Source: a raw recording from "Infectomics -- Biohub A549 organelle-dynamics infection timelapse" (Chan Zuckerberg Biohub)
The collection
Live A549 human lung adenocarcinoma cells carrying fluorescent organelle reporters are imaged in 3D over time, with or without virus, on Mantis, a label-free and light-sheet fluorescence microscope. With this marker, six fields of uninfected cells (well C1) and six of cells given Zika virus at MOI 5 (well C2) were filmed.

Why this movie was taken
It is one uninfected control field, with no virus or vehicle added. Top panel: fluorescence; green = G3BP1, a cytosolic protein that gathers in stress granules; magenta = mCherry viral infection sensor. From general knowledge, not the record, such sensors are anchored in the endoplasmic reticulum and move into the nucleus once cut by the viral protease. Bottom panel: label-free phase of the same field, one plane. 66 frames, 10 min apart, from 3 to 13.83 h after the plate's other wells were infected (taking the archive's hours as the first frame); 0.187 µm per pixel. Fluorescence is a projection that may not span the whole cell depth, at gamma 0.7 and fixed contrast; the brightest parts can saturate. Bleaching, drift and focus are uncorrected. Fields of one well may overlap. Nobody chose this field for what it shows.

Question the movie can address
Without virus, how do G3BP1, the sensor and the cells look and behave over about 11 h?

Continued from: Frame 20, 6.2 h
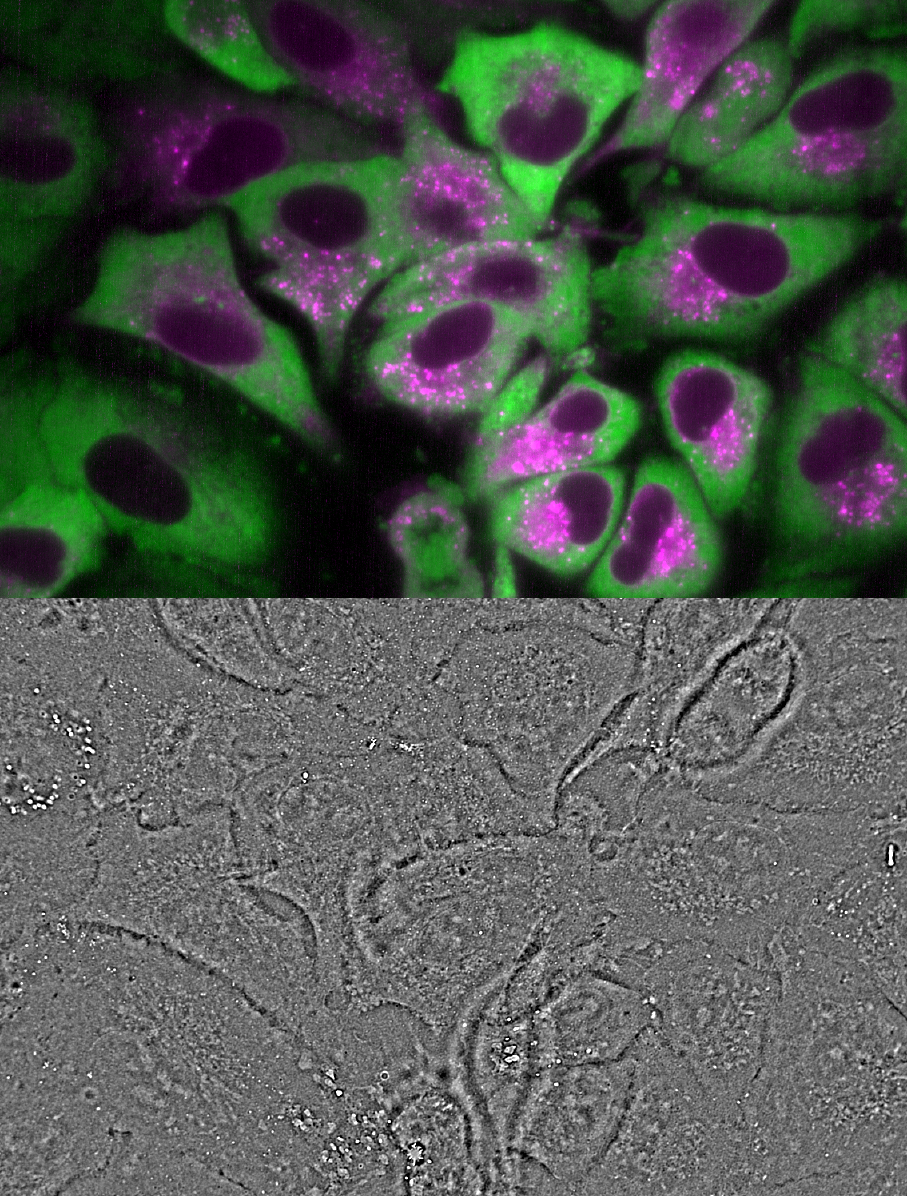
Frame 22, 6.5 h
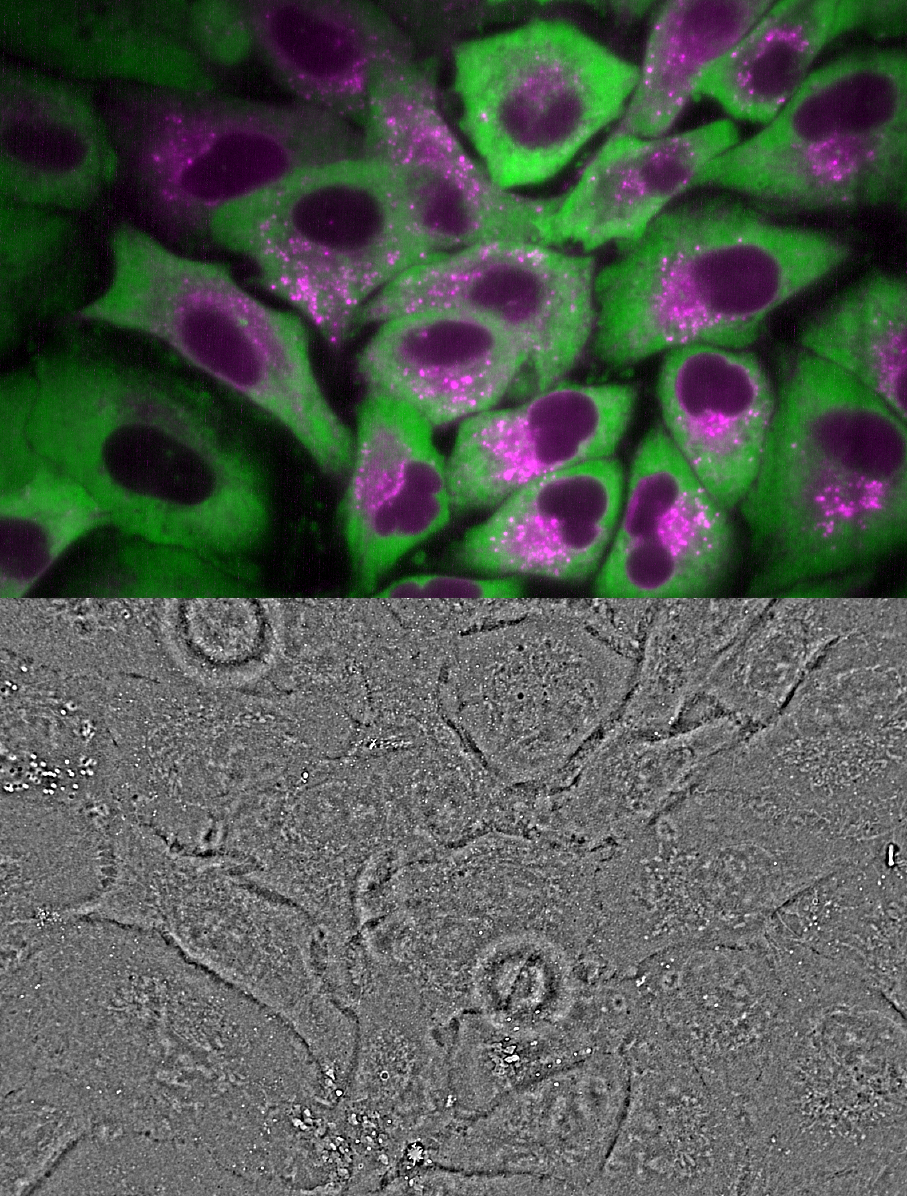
Both suspected mitoses are confirmed, so division is adding cells and helping to fill the remaining gaps. By 6.3 h the contracted lower-edge cell has become one daughter with a lobed nucleus, and a second nucleus shows at the field's edge. The upper cell has split into two, and by 6.5 h its lower daughter is a tapered cell filling the space beside the G3BP1-bright cell.

The earlier daughters' nuclei expand, but several become notched or bilobed, so smoothing is not steady. The notches often face the puncta clusters, perhaps marking a centrosome-Golgi region indenting a soft new nucleus.

The upper-margin cell keeps its nucleus, so its blur was probably overlap, not prophase. The wedge is no longer distinct; a phase-ringed round body near its last position may be the wedge balling up. Near the upper edge, the cell that compacted earlier lengthens into a spindle, then rounds, and its G3BP1 dims by 6.5 h, probably because it rises beyond the projected depth; mitosis or detachment is possible.

G3BP1 forms no clear granules.

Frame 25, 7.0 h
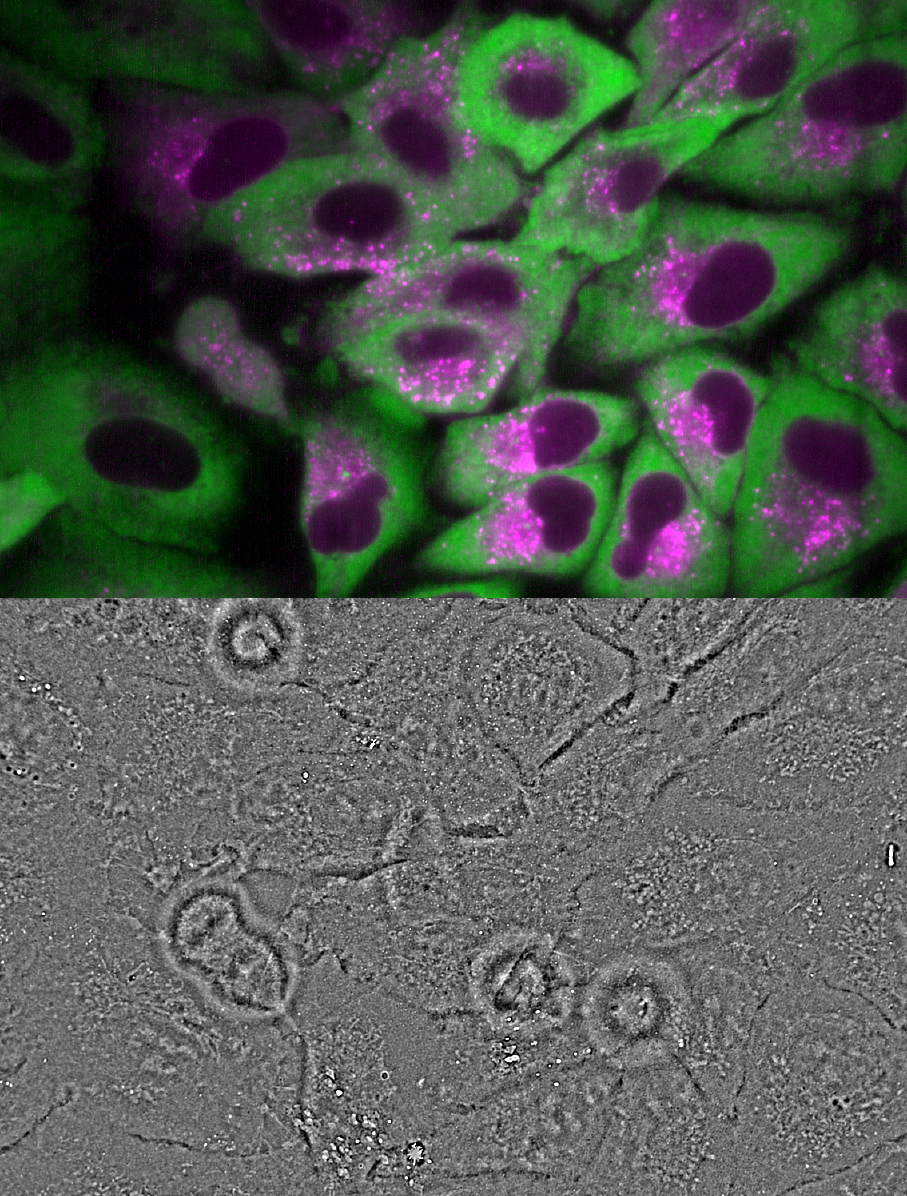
Another cell leaves the flat sheet, probably to divide. The long cell beside the group is still spread around a sharp nucleus at 6.7 h. By 6.8 h it narrows, G3BP1 enters the former nuclear area, and sensor puncta gather centrally, as expected after envelope breakdown. By 7.0 h it is a short, two-lobed body on fine retraction fibres. The waist could be a cleavage furrow, but without visible daughter nuclei, incomplete rounding or detachment remain possible. Its dimmer G3BP1 probably reflects cytoplasm rising beyond the projected depth.

Its shrinkage, and a neighbour drawing in its puncta-filled tail, reopen cell-free space. Elsewhere, the upper daughter spreads a ragged lamella. Several young nuclei lose lobes, while one stays dumbbell-shaped.

The upper round body shows no daughters after 30 min, which is unlike the quick divisions nearby; loosened adhesion, a delayed mitosis or detachment could explain it. A second ringed body appears over the sheet by 7.0 h without matching G3BP1. Anything standing above the projected depth would look like this, so neither ringed body near the wedge's last position can yet be identified. G3BP1 forms no clear granules.

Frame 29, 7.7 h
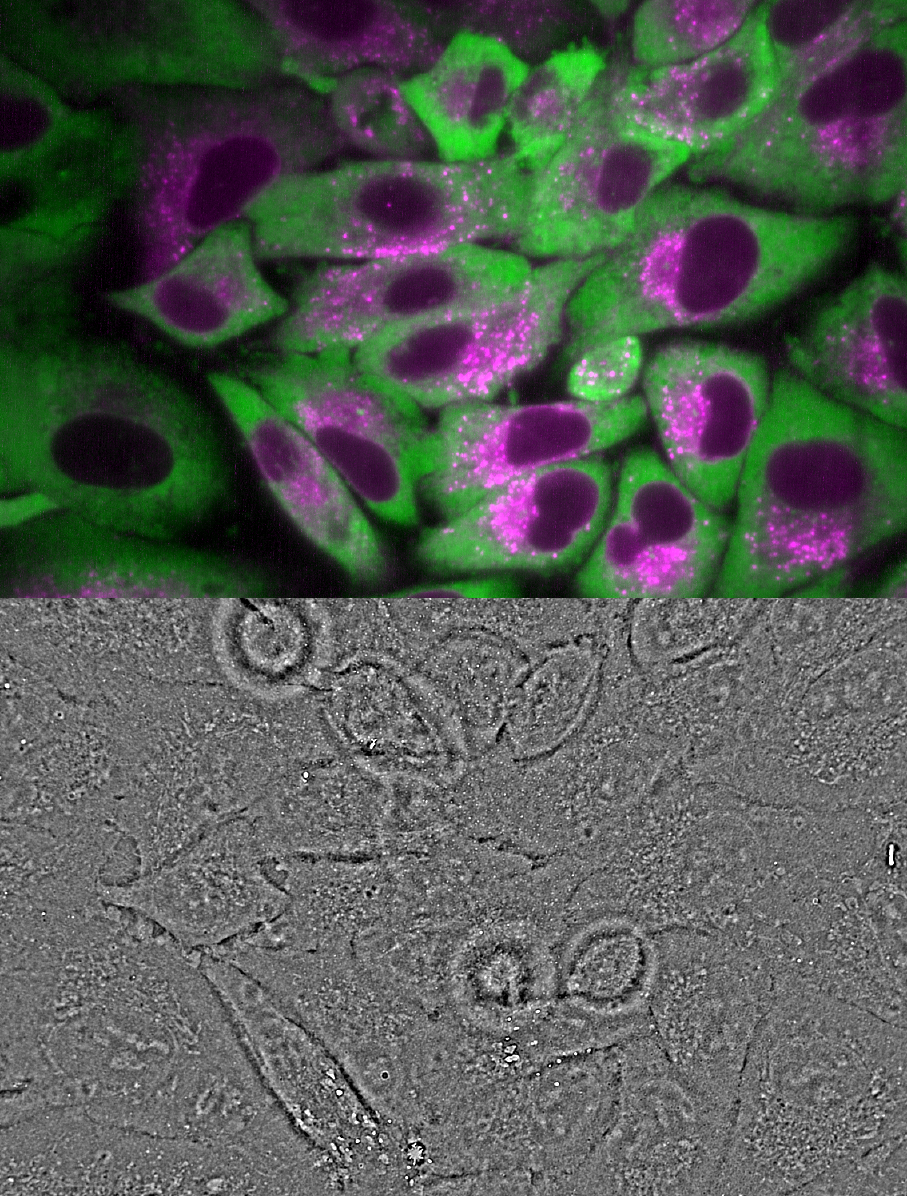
Two more uninfected cells complete mitosis, and their daughters help refill the reopened gap. The two-lobed body was dividing, so its waist was a cleavage furrow: by 7.2 h it is two daughters, the lower with a lobed young nucleus. By 7.7 h the upper is angular and the lower a long spindle pressed along its neighbour. The G3BP1-bright cell rounds up at 7.2 h, is two daughters by 7.3 h, then spreads ragged lamellae; this apparent 20-min mitosis keeps the frame interval in doubt. Beside it, a cell rounds by 7.7 h with its puncta ringing the centre, probably entering mitosis.

The second ringed body comes into the projected depth: from 7.2 h it shows bright G3BP1 and sensor puncta but no nucleus, then flattens from about 8 to 11 µm across. It is probably the wedge reattaching, either as an enucleate fragment or as a small cell whose nucleus lies outside the projected depth. Its dense puncta could hide small granules; elsewhere none are clear.

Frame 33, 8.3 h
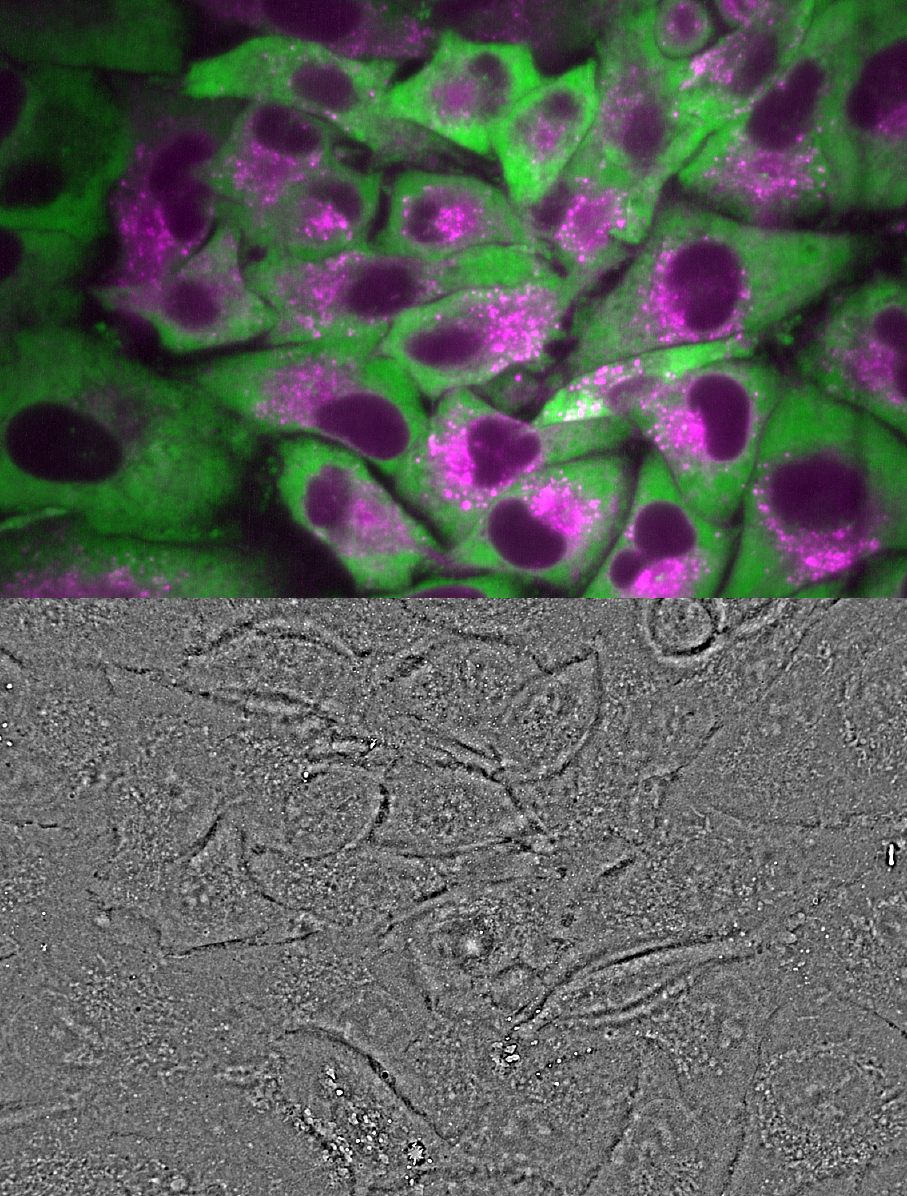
The sheet keeps proliferating while rounded cells rejoin it. The upper-margin cell, still flat around an intact nucleus at 7.8 h, narrows and loses its nuclear boundary by 8.0 h, is a dim dumbbell by 8.2 h as its cleavage furrow closes, and forms two daughters with nuclei by 8.3 h. Two small, puncta-filled round bodies at the upper edge are probably another pair.

The upper round body is a living, nucleated cell that has not visibly divided: it shows bright G3BP1 around a single nucleus by 8.0 h and flattens into a long, tapered cell by 8.3 h. Its roughly 90 min as a rounded body therefore probably reflects weak adhesion rather than mitosis. The neighbouring cell with ringed puncta has no traceable outcome, because overlap hides any sister.

The supposed enucleate fragment stretches to roughly 40 µm, a long wedge again. A G3BP1-poor oval with weak sensor signal now lies in its middle, so it may be a small nucleated cell.

One young notched nucleus turns with its puncta cluster, consistent with a linked centrosome-Golgi region. G3BP1 forms no clear granules.

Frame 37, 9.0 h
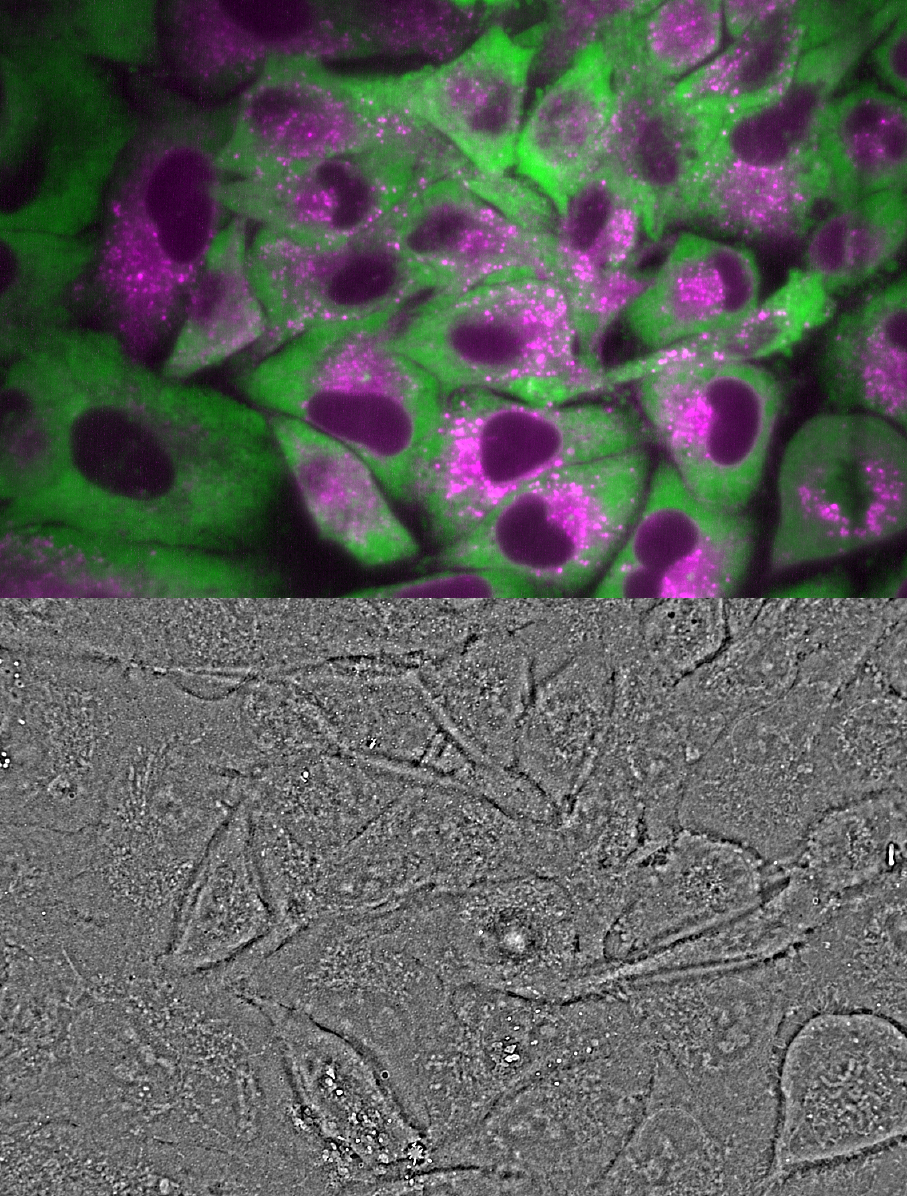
Proliferation continues, and one division again opens a gap that its daughters refill. The large triangular cell above the long wedge is still flat at 8.5 h. By 8.7 h sensor puncta push into its nuclear area, perhaps because centrosomal microtubules indent the envelope before it breaks down. By 8.8 h there are two small rounded daughters in cleared space; by 9.0 h one has spread around a notched nucleus facing its puncta. That is very fast for mitosis, deepening my doubt about the frame interval.

The broad cell below rounds between 8.8 and 9.0 h. A narrow band excluding G3BP1, flanked by arcs of puncta, is probably its metaphase plate, with the spindle keeping compartments outside.

The wedge stretches to about 60 µm, its bright front entering the vacated side. Its pale oval travels with it, favouring a small nucleated cell over an enucleate fragment.

G3BP1 forms no clear granules, and no reformed nucleus shows unusual sensor signal.

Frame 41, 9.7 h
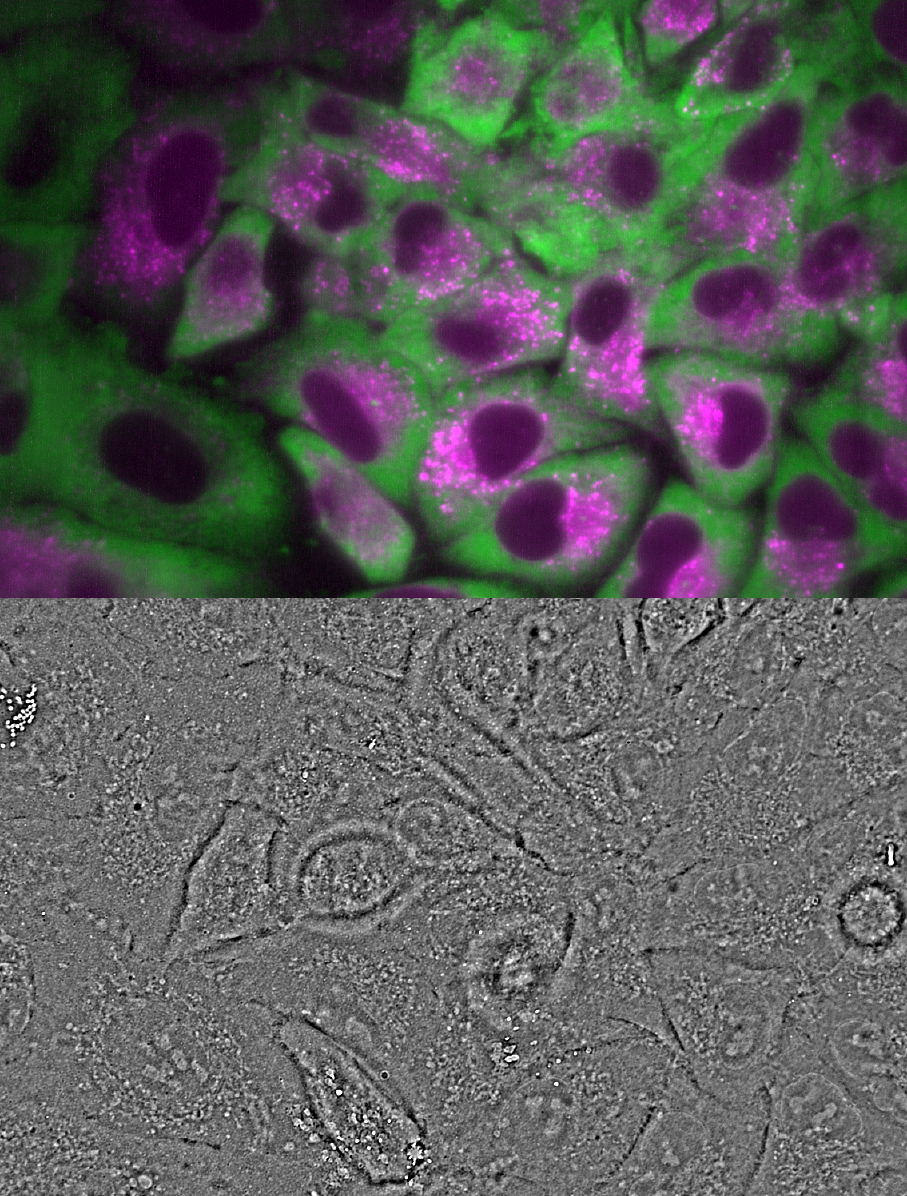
The sheet keeps dividing and closes over the space the long wedge leaves. The broad cell I read as metaphase has produced a daughter with a lobed nucleus by 9.2 h, which is smooth and rounded by 9.7 h; its sister probably lies at the field's edge. In the centre another cell, flat around its nucleus at 9.5 h, is round by 9.7 h, with no nuclear outline and its puncta split into two dim clusters, probably in mitosis.

At 9.2 h the wedge's outline still spans the gap, although its bright cytoplasm shows mainly at the front and a new daughter spreads over its middle. By 9.5 h it has let go and become a phase-ringed body about 10 µm wide, with G3BP1 and puncta beneath. By 9.7 h that fluorescence no longer matches the ring, probably because the balled-up wedge rises above the projected depth. The pale oval is hidden at this stage, so its nature stays open.

The tapered cell at the upper edge slides under its G3BP1-bright neighbours. Its ridged outline probably leads to a bright patch reaching the centre by 9.7 h, where the wedge cannot be, since the ringed body is visible elsewhere.

The central puncta-rich cell moves its nucleus roughly 15 µm into the vacated side, puncta leading. G3BP1 forms no clear granules.

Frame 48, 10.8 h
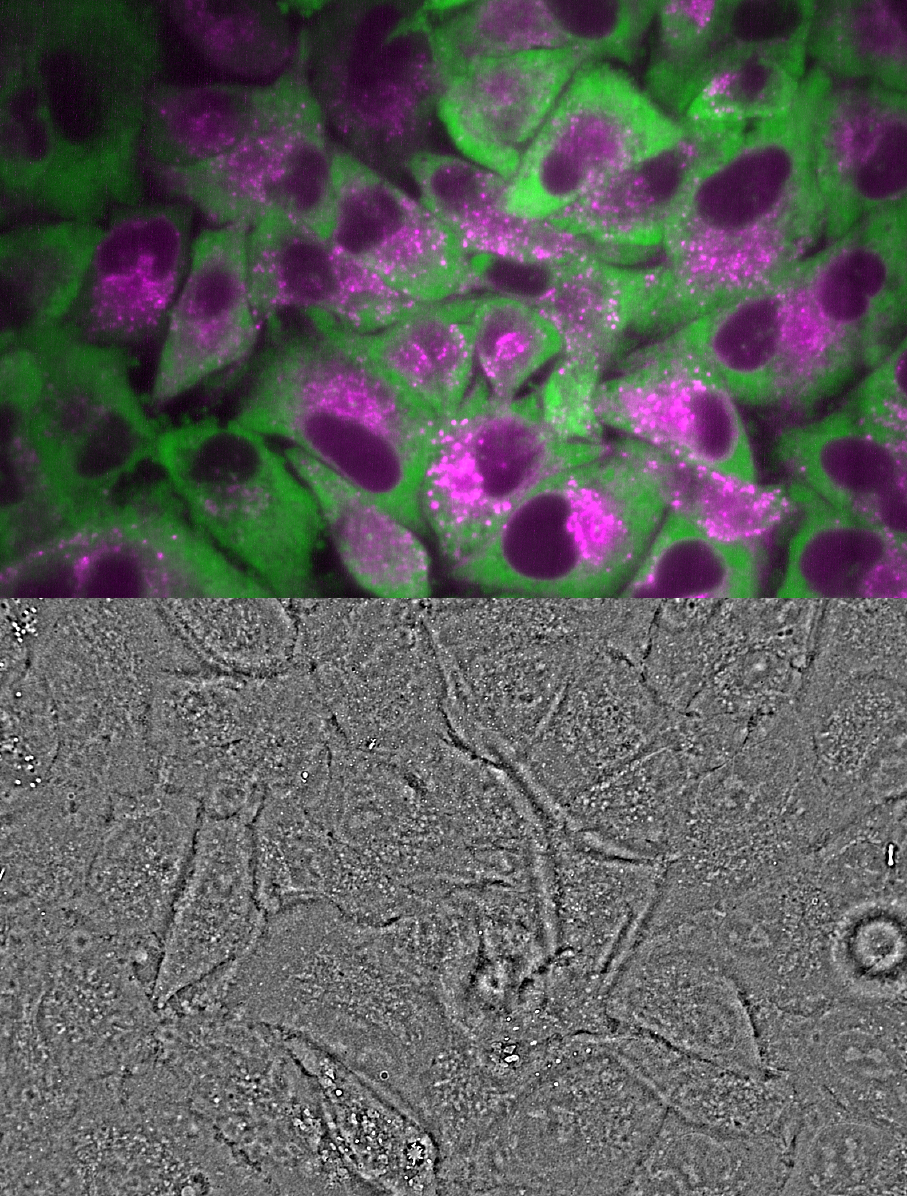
Three more uninfected cells divide, each by a slightly different visible route. A different central cell, also rich in puncta, is still flat at 10.0 h, rounds with puncta gathered inside by 10.3 h, and is two small daughters by 10.5 h. Their puncta still crowd over the nuclei at 10.8 h, but this granular signal is probably clustered or overlying compartments, not sensor released into the nucleus. The large-nucleus cell at the sheet's edge contracts by 10.5 h and forms two daughters by 10.7 h, one with puncta in its nuclear cleft. The broad cell below loses its nucleus by 10.5 h, blebs vigorously at 10.7 h as two chromosome-like bars separate, and has two daughters respreading by 10.8 h. The cell that was round at 9.7 h shows a small nucleus by 9.8 h that then enlarges, as after division, though overlap hides its sister.

The migrating puncta-rich cell slides about 30 µm further, past its triangular neighbour. The central G3BP1-bright body, without a visible nucleus, draws out into the slot it leaves. It is not the wedge, since the phase-ringed body was visible elsewhere at the same time. That ring stays put with no bright G3BP1 beneath it, consistent with a balled-up wedge above the projected depth, though loose material is possible. G3BP1 forms no clear granules.

